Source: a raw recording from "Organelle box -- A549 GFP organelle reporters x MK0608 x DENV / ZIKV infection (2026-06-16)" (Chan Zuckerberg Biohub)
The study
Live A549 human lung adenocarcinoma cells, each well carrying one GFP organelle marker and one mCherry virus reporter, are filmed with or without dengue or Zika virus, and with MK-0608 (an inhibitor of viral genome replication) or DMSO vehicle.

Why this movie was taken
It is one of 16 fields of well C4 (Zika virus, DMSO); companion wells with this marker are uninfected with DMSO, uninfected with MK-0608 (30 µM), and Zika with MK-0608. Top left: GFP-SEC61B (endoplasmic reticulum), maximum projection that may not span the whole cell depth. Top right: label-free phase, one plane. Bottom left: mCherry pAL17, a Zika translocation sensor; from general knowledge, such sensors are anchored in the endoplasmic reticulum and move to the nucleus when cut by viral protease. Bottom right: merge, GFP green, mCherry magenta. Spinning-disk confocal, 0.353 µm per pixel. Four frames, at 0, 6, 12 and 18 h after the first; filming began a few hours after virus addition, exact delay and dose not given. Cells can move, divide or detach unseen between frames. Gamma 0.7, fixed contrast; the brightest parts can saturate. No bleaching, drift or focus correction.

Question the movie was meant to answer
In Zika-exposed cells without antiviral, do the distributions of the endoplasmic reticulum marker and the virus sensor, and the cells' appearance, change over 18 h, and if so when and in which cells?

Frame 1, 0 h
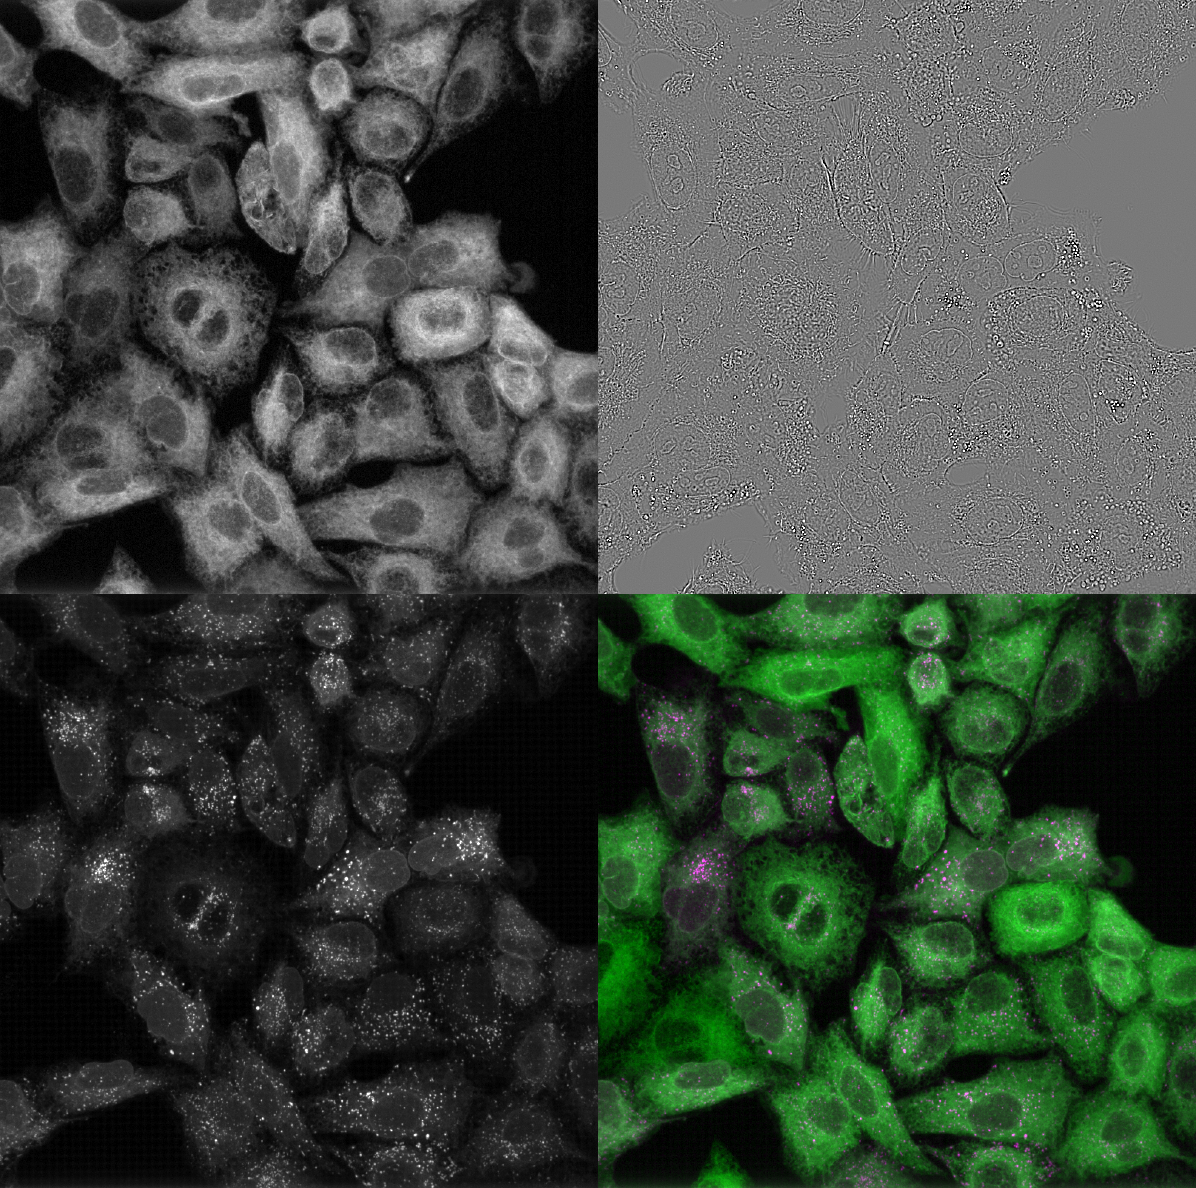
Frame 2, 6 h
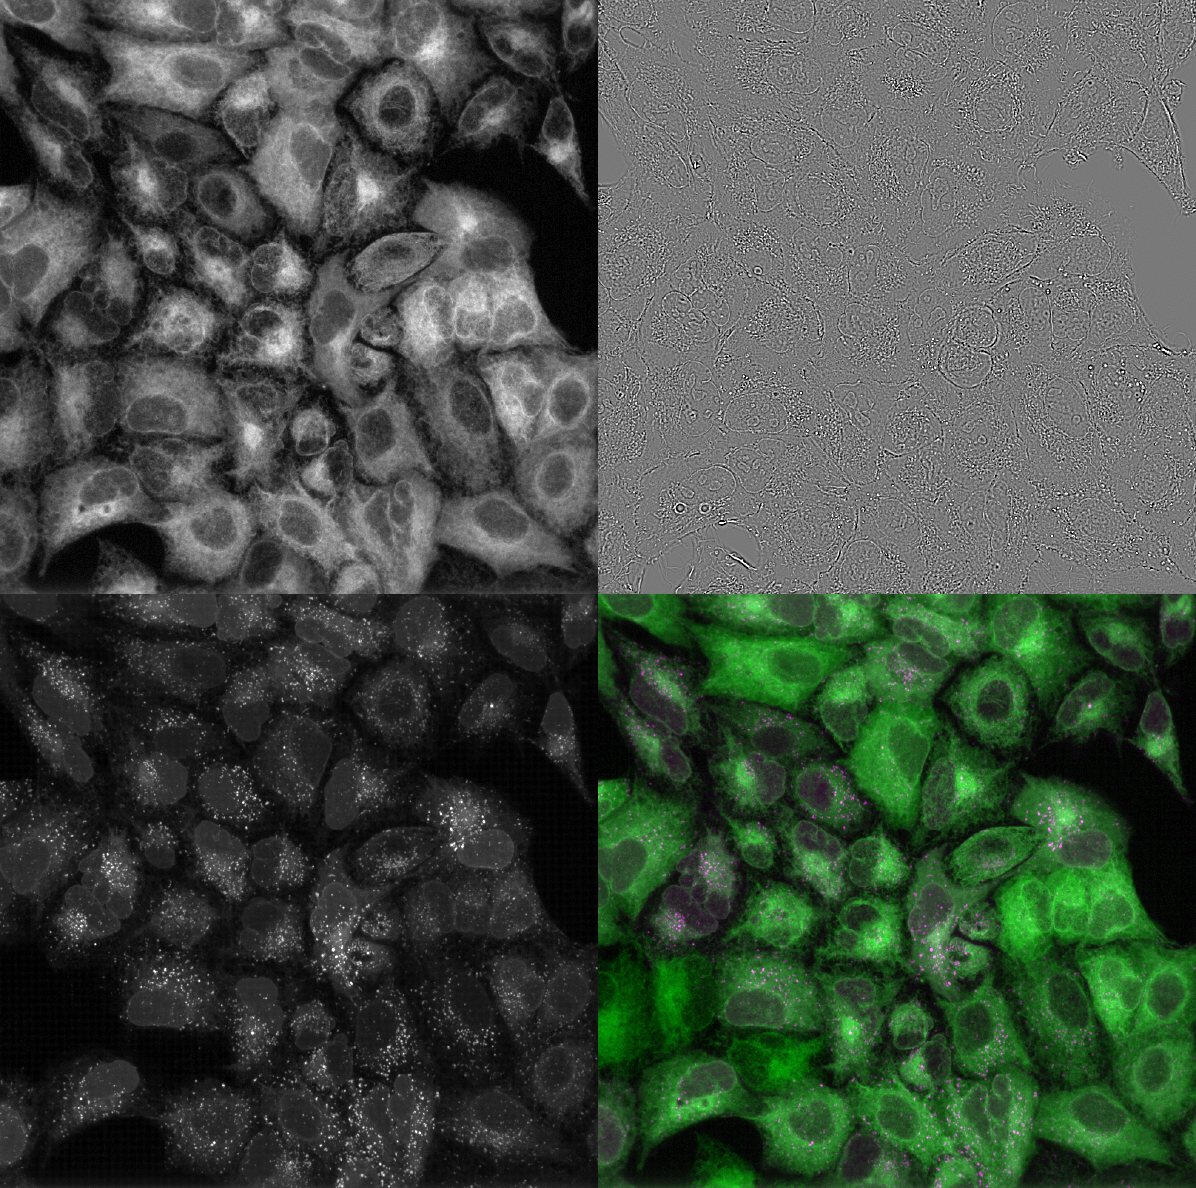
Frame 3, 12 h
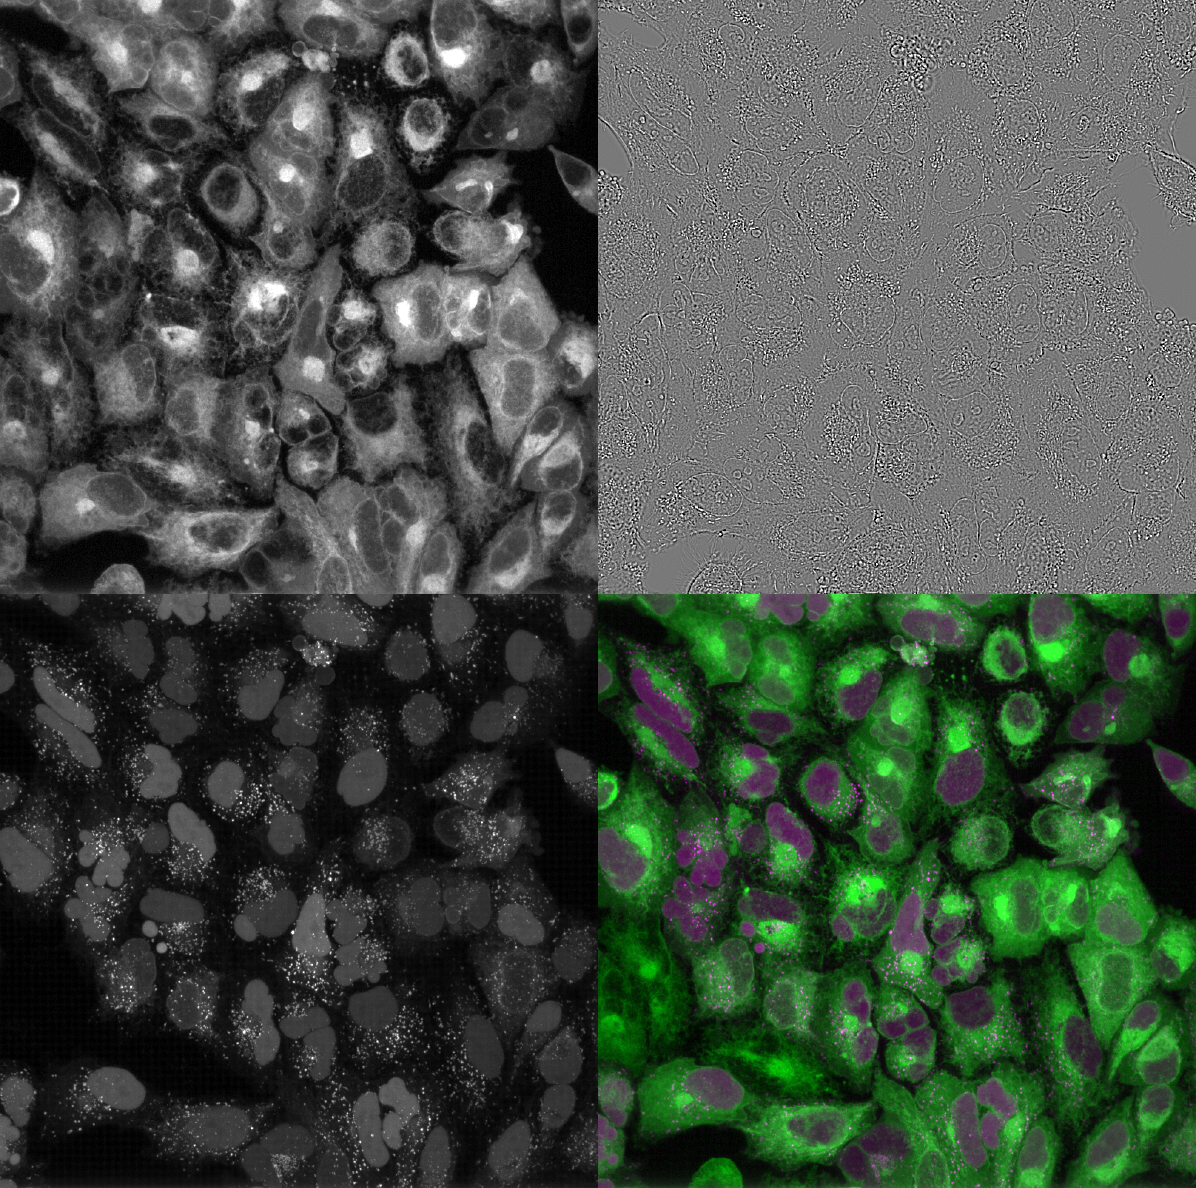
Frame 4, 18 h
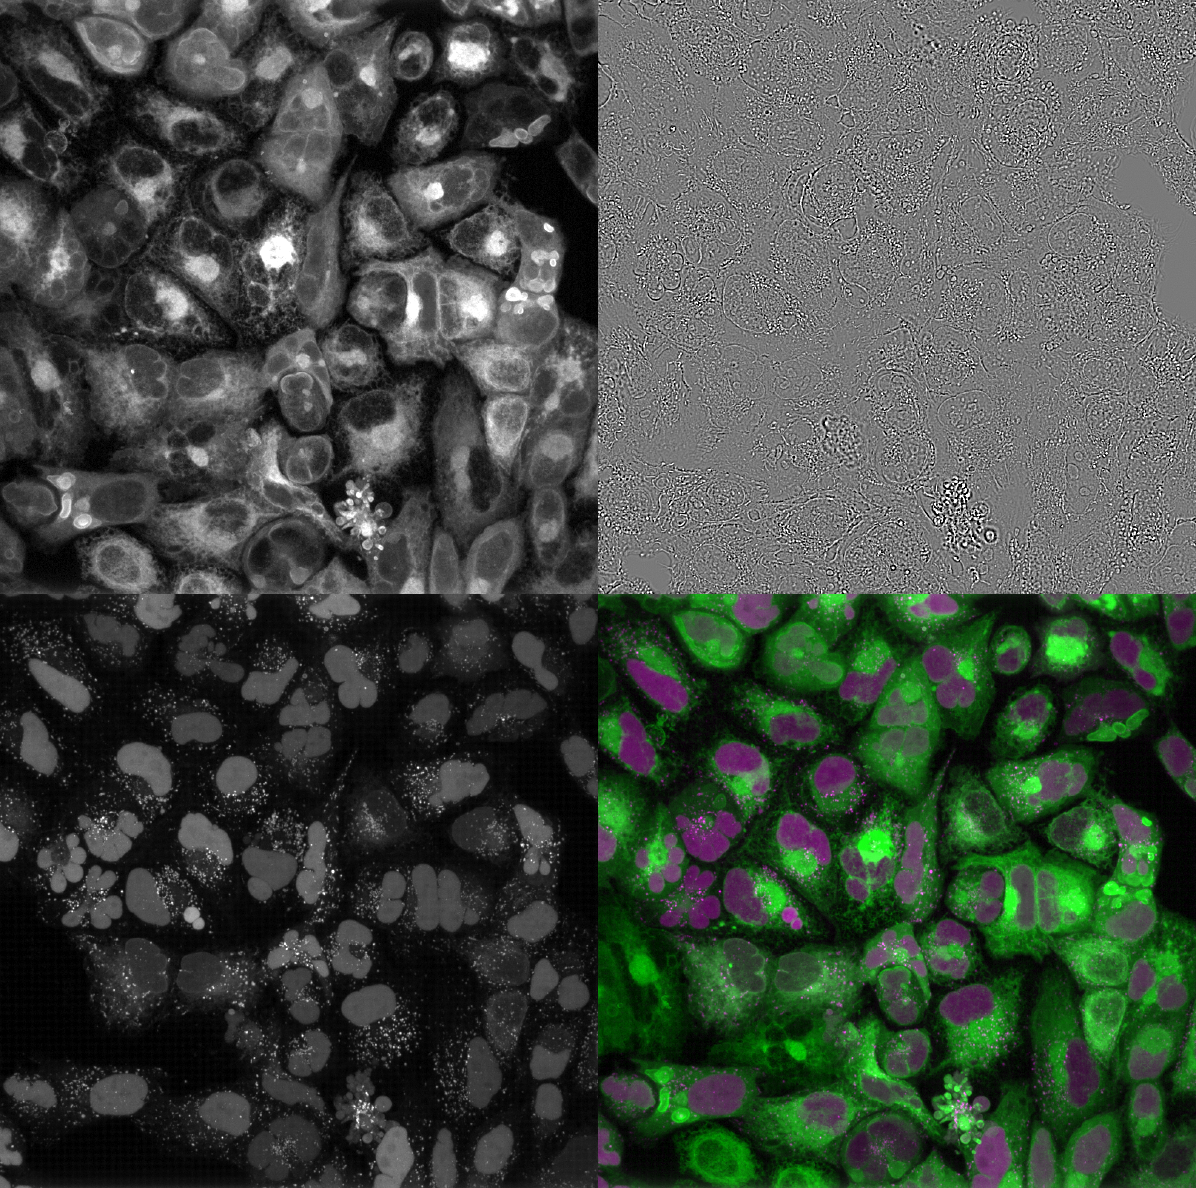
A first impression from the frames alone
Hollow, bright-rimmed ER bodies appear late, including in a cell whose other ER is dim. Frames: at 12 h dense ER is mostly solid patches or blocks. At 18 h a few cells contain discrete bodies with bright SEC61B rims and darker interiors, or short rods. In the upper-right example the remaining ER looks dim, and the probable same cell at 12 h was also dim in SEC61B. Knowledge: overexpressed ER membrane proteins can stack ER into organised whorls, and flaviviruses make convoluted membranes. Inference: a low-SEC61B cell making rimmed bodies argues against simple marker excess. These may be a late stage of virus-induced ER, ER wrapped around an SEC61B-free core (lipid droplet, viral protein store, autophagic cargo), or swollen cisternae. The cores could differ from the solid bodies seen earlier.

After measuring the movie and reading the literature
Bright-edged ER bodies late in Zika-infected cells
After 18 hours of filming, about one in twenty Zika-exposed cells holds a few sharp-edged bodies of endoplasmic reticulum marker, often with a bright rim; a few of these cells carry little marker, but most of those that could be followed carried a lot.

First, what cannot be settled. Only maximum projections exist, with one well per condition and one field opened per control. Multilayering, ER stress and a need for replication are untested: they need z-stacks, electron microscopy, PERK inhibition and endogenously tagged SEC61B.

By 18 h, 12 of 258 nuclear objects in four Zika+DMSO fields belong to cells with discrete, sharp-edged SEC61B bodies: round, rod-like, angular or nested, usually several per cell. The first reader's cells are among them, with a further one at lower left. Phase outlines match several bodies, so display scaling alone did not make them. 'Hollow' is too strong. Seventeen of 30 bodies, in 10 of 12 cells, pass a rim test, but so do 19% of ordinary bright blobs, even in uninfected cells. Rim/core is mostly below what an empty thin shell should give. Some rims could come from projection or chance; the sharp outlines were judged by eye, unblinded.

The link to infection is suggestive. The uninfected field had 0 of 71 (p=0.077 alone). The MK-0608 field had 0 of 50 at 18 h, but some ragged rings and one patch of small rimmed bodies at 12 h. These p values treat cells as independent.

The argument against marker excess is half right. Two body cells, including the reader's, were among the dimmest at 6, 12 and 18 h. But 5 of the 7 cells that could be linked to 12 h were in the top fifth for SEC61B, against 19 of 116 others (p=0.003); at 6 h it was 2 of 6. High marker is not required, but it may help. A fall of SEC61B outside the bodies, strong in my first estimate, weakened to p=0.04-0.09 once both times were treated alike; the mean including bodies shows no difference (p=0.42), and one cell rose. Texture, sensor level, nuclear-envelope signal and phase clarity also showed no difference.

The nearest paper I opened shows GFP-SEC61B whorls of similar shape, size and number in drug-stressed cells, confirmed by EM and not enhanced by SEC61B overexpression (PMC8026990). Zika activates PERK in A549. I favour infection-associated stacked ER (45%) over marker-driven stacking (22%), dilated cisternae (20%), wrapped cargo (8%) and artefact (5%). Published Zika work that I opened describes perinuclear compartments, crescents and aggresomes. What is left as new is a known kind of structure in a minority of live Zika-exposed cells, from one well.

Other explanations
1) Stacking driven by the GFP-SEC61B marker (OSER), perhaps set off by infection (about 22%). For: 5 of 7 linked cells in the top fifth at 12 h (p=0.003). Against: 'a' and 'k' are among the dimmest at 6, 12 and 18 h; 0 of 71 uninfected objects with the same marker. The 12 h level may already include Zika-induced ER growth; at 6 h only 2 of 6 were in the top fifth. 2) Dilated ER cisternae or Zika vacuoles (about 20%). For: outlines in phase for several bodies (c, d, j, k); ER-derived vacuoles and paraptosis-like death in Zika infection (PMC6971992). Against: rim/core mostly below the 2 or more simulated for an empty shell; nested bodies; phase texture no clearer than in solid patches (p=0.92). 3) ER around viral protein, lipid or autophagic cargo (about 8%): no stain tests it; cores usually contain marker. 4) Projection edges or folds, resizing or debris (about 5%). For: the rim test also passes 19% of ordinary bright blobs, so some rims may be chance or projection. Against: phase outlines; attached cells with intact nuclei.

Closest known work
Nearest, opened: PMC8026990: GFP-Sec61 beta ER rings/whorls under drug-induced ER stress; same marker, similar oval shape, size and number per cell. Differs: trigger, cell type, nearly every cell affected, EM shown; it also mentions whorls in herpes simplex infection. Also opened: PMC10754076 live ZIKV ER clusters merging into perinuclear compartments, like the solid patches; PMC7708840 dense Sec61 beta-GFP crescent in Zika-infected U87; PMC13288479 ZIKV/WNV aggresomes in A549; PMC6971992 review citing Monel 2017 on Zika vacuoles (Monel not opened); PMC8265652 sustained PERK activation by Zika in A549; PMC9640912 dengue sensor and ER expansion. Left as new: such bodies in a minority of live Zika-infected cells. Searches 17-19, 21, 22, 27, 28, 30, 35 covered only open PMC titles and abstracts; passages, not whole papers, were read.

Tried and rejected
Automatic ring detector found blebs and nuclear lobes, with hits in controls, and missed saturated bodies. Refined rim test is not specific (19% of ordinary blobs pass). Differences not found: ER texture (p=0.17), nuclear sensor (p=0.41), nuclear-envelope SEC61B (p=0.77), phase texture (p=0.92), 18 h SEC61B (p=0.72). My first marker-fall estimate was biased by one-sided masking and is replaced. mCherry at rims is confounded by puncta and nuclei. In a check two of the 'solid' control coordinates missed their target and are ignored.

